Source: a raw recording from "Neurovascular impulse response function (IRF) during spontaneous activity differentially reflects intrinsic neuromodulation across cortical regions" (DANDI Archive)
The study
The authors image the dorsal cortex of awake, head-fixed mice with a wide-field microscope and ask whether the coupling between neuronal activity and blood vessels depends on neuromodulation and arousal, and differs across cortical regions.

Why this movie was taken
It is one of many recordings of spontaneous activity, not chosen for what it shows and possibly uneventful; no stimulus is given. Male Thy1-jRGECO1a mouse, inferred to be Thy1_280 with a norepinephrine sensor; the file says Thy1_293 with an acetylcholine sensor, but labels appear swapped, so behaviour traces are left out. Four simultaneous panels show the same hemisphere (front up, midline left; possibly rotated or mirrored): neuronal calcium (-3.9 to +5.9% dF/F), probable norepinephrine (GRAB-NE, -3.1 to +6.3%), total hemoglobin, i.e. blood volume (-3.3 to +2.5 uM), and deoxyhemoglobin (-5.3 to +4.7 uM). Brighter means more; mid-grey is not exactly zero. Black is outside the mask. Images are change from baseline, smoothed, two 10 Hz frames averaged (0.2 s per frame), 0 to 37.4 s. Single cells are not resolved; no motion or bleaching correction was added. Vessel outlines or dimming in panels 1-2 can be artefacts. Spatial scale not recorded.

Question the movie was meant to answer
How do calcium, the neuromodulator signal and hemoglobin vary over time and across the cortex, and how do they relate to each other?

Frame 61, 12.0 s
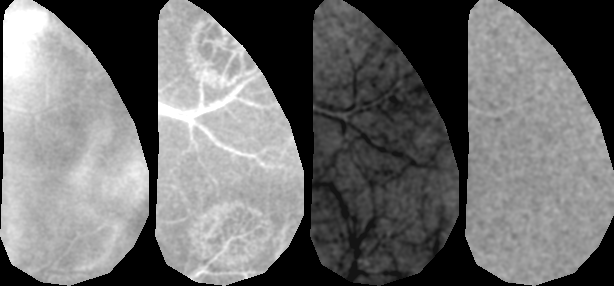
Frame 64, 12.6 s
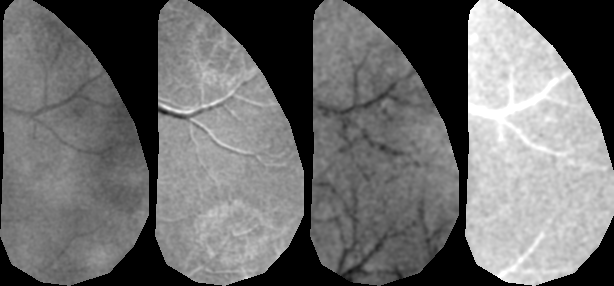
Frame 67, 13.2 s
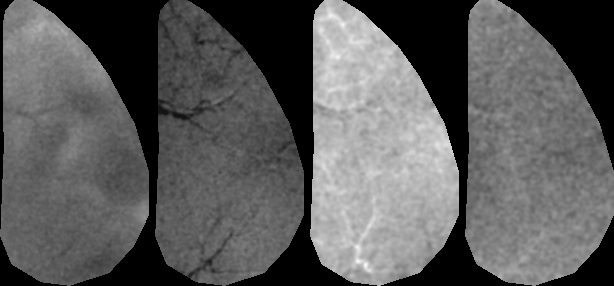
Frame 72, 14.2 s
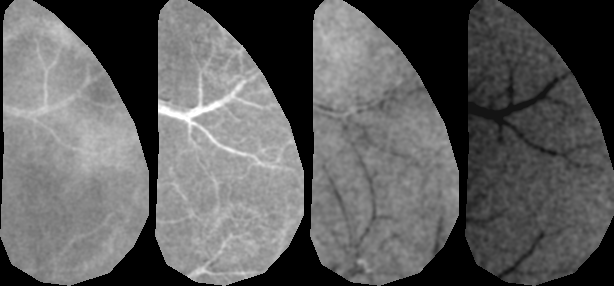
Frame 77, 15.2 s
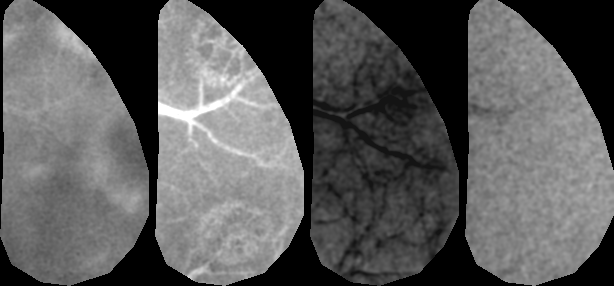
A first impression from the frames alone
Neuronal silence may be followed by a local blood deficit: an inverse neurovascular response. Central neurons fall deeply quiet at 28.4 s. By 28.8 s tissue in an overlapping central-lateral territory holds less blood than its surroundings, and this lasts to 29.8 s. Looser parallels exist. Medial and frontal cortex is silent at 18.4 s, and a dark blood patch centred on the vein fork is present at 19.2 s. Central cortex is suppressed from 26.0 to 26.6 s, with a dark central patch and emptied central vessels at 26.6 s. The notes link firing to dilation but treat the silences only as neural events. Loss of tonic dilator drive, or active inhibitory vasoconstriction, could produce a fast local deficit. Similar dark patches at 16.6 and 24.4 s follow weaker or differently placed suppression, so the link is a guess from few events.

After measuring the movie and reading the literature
Quieter cortex briefly holds relatively less blood
When a patch of mouse cortex becomes quieter than the rest of the hemisphere, it usually (86 of 122 dips in six clips) holds slightly less blood than the rest about one second later, which looks like the ordinary activity-to-blood link running downwards and not a special response to silence.

The first reader saw central cortex fall quiet, then hold less blood than its surroundings, and proposed an inverse neurovascular response. The main limit comes first: without subtracting the hemisphere mean, troughs are not followed by a blood fall (34 of 75; 0 of 6 movies). Everything below concerns relative changes.

The patch is real. At 29.2 s, central-lateral cortex held 0.83 uM less haemoglobin than the hemisphere mean, and a deficit of 0.29-0.30 uM persists, averaged over 28.6-29.8 s, after block-wise global regression. Its stated partner is wrong: calcium at 28.0-28.4 s does not match it (r 0.05). Calcium at 26.8-28.2 s does (r 0.87; best of 111 distant sets 0.67). Both parallels fail as paired. Within this patch, only 3 of 8 troughs preceded a clear fall, and only 2 of 6 blood minima followed clearly low calcium.

Across six movies, local calcium leads relative blood volume by about one second in 6 of 6, also after block-wise regression. A relative fall follows 86 of 122 merged troughs, beating time shifts in 4 of 6 movies, or 3 of 6 after that regression. Rises follow 113 of 156 peaks. Separate kernels for rises and falls do not predict better than one, and the relation runs smoothly through zero. The link therefore looks like ordinary coupling running downwards. Reduced dilator drive is inferred; cause and mechanism are untested.

Calcium predicts the patch's shape (r 0.61) but a third of its depth. The residual, about 1.5 SD, recurs at 14.6-16.2 s. Arousal-linked constriction may contribute: probable norepinephrine and global blood volume are opposed (r -0.80). Simple norepinephrine and global-gain models did not reproduce the patch.

Could processing have produced it? Mean subtraction forces some regions below average, and smoothing enlarges patches. Neither explains a one-second lead that fades with distance in 6 of 6 movies. Leakage into calcium should peak at zero lag, and does not. Frame averaging limits timing to 0.2-0.3 s. These are short excerpts, several drawn from pupil-variable halves, from four labelled or inferred animals; full recordings could change the counts. Projection does not apply, but depth is not resolved.

The dataset's description already treats blood signals as an impulse response to calcium modified by norepinephrine; the paper was unavailable. Nearest opened is PMC10592480, linear coupling in awake mice. Cortical silencing lowers blood volume in PMC8795561, and inhibitory constriction appears in PMC4933561. What remains new is a small trough count that known coupling predicts.

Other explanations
1) A dedicated constrictor or rectifying response to silence (about 5%). For: residual at frames 146-151; kernel sum larger for negative calcium in 2 of 6 movies. Against: sign-specific kernels do not help; steeper slope below zero in 1 of 6.
2) Regionally uneven global or norepinephrine-linked constriction (about 35% as a substantial contributor to this patch). For: probable NE and HbT are globally opposed, r -0.80 here; NE rises around 28.4-29.8 s and most of the absolute blood fall is hemisphere-wide; gain maps repeat, r 0.93; 15.4 s minimum at high NE without prior calcium deficit. Against: global gain predicts -0.03 of -0.36 uM, and NE alone the wrong pattern, r -0.42; the patch stays at -0.29 uM after block-wise regression of global HbT and NE at zero lag. Near-zero NE-HbT lag may be absorption left in the green channel.
3) Mean subtraction creating relative patches (about 10% for the general link). For: absolute test fails in 6 of 6. Against: link survives block-wise regression with a lag of 0.9-1.2 s in 6 of 6 and decays with distance; mean subtraction alone gives no reason for a one-second lead.
4) Haemoglobin leakage into calcium (about 5%). For: shared optics, visible vessels. Against: zero-lag r 0.11-0.38 is below the one-second value in 6 of 6.
5) Standing pattern or drift in this patch (about 10%). For: partly present at frames 125-134; dark patches below -0.3 uM in 68-99% of frames. Against: r 0.87 with earlier calcium.
6) Clipping or frozen frames: rejected.

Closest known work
NEAREST OPENED: PMC10592480 (passages). Awake mice, wide-field red calcium and haemodynamics; neural events are followed by HbT rises, consistent with linear convolution. Same kind of signals and positive coupling; the passages read do not single out troughs. Left as new: only a small trough-by-trough count that this coupling predicts.
PMC8795561 (opened, passages): 20 s optogenetic silencing lowers blood volume at the silenced site and connected areas. Same direction and causal; evoked, and fMRI.
PMC4933561 (opened, passages): inhibitory neurons can constrict arterioles through NPY-Y1; cites Devor et al. 2007 on suppressed activity with concurrent constriction (not opened, not found). Mechanism not testable here.
PMC4922613 (opened, passages): splits haemodynamics into global arousal-linked and local parts; no calcium.
PMC11177117 (opened, passages): four-channel system with haemodynamic correction of green signals; no trough analysis in those passages.
PMC11792086 (opened; search terms matched nothing). PMC12342811 (not opened, listing only): fMRI deactivation matched to firing decreases.

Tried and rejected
Pairing the 28.4 s trough with the patch 0.4 s later (no map relation). The 18.4 and 26.0 s parallels as paired (within nulls). Absolute, not mean-subtracted, troughs (34 of 75, 0 of 6 movies). Sign-specific kernels (no gain). NE-only and global-gain models (do not predict the patch). Clipping and repeated frames. The shifted-map null was uninformative for small shifts because signals are smooth, so it was replaced by distance decay. Positive control, merged calcium peaks: mean removed, 6 of 6 movies at p<0.05; absolute signals, 3 of 6, so the absolute test has limited power and does not disprove absolute coupling. Not possible here: optogenetic silencing, vessel diameter, full-length recordings, behaviour traces for this file.

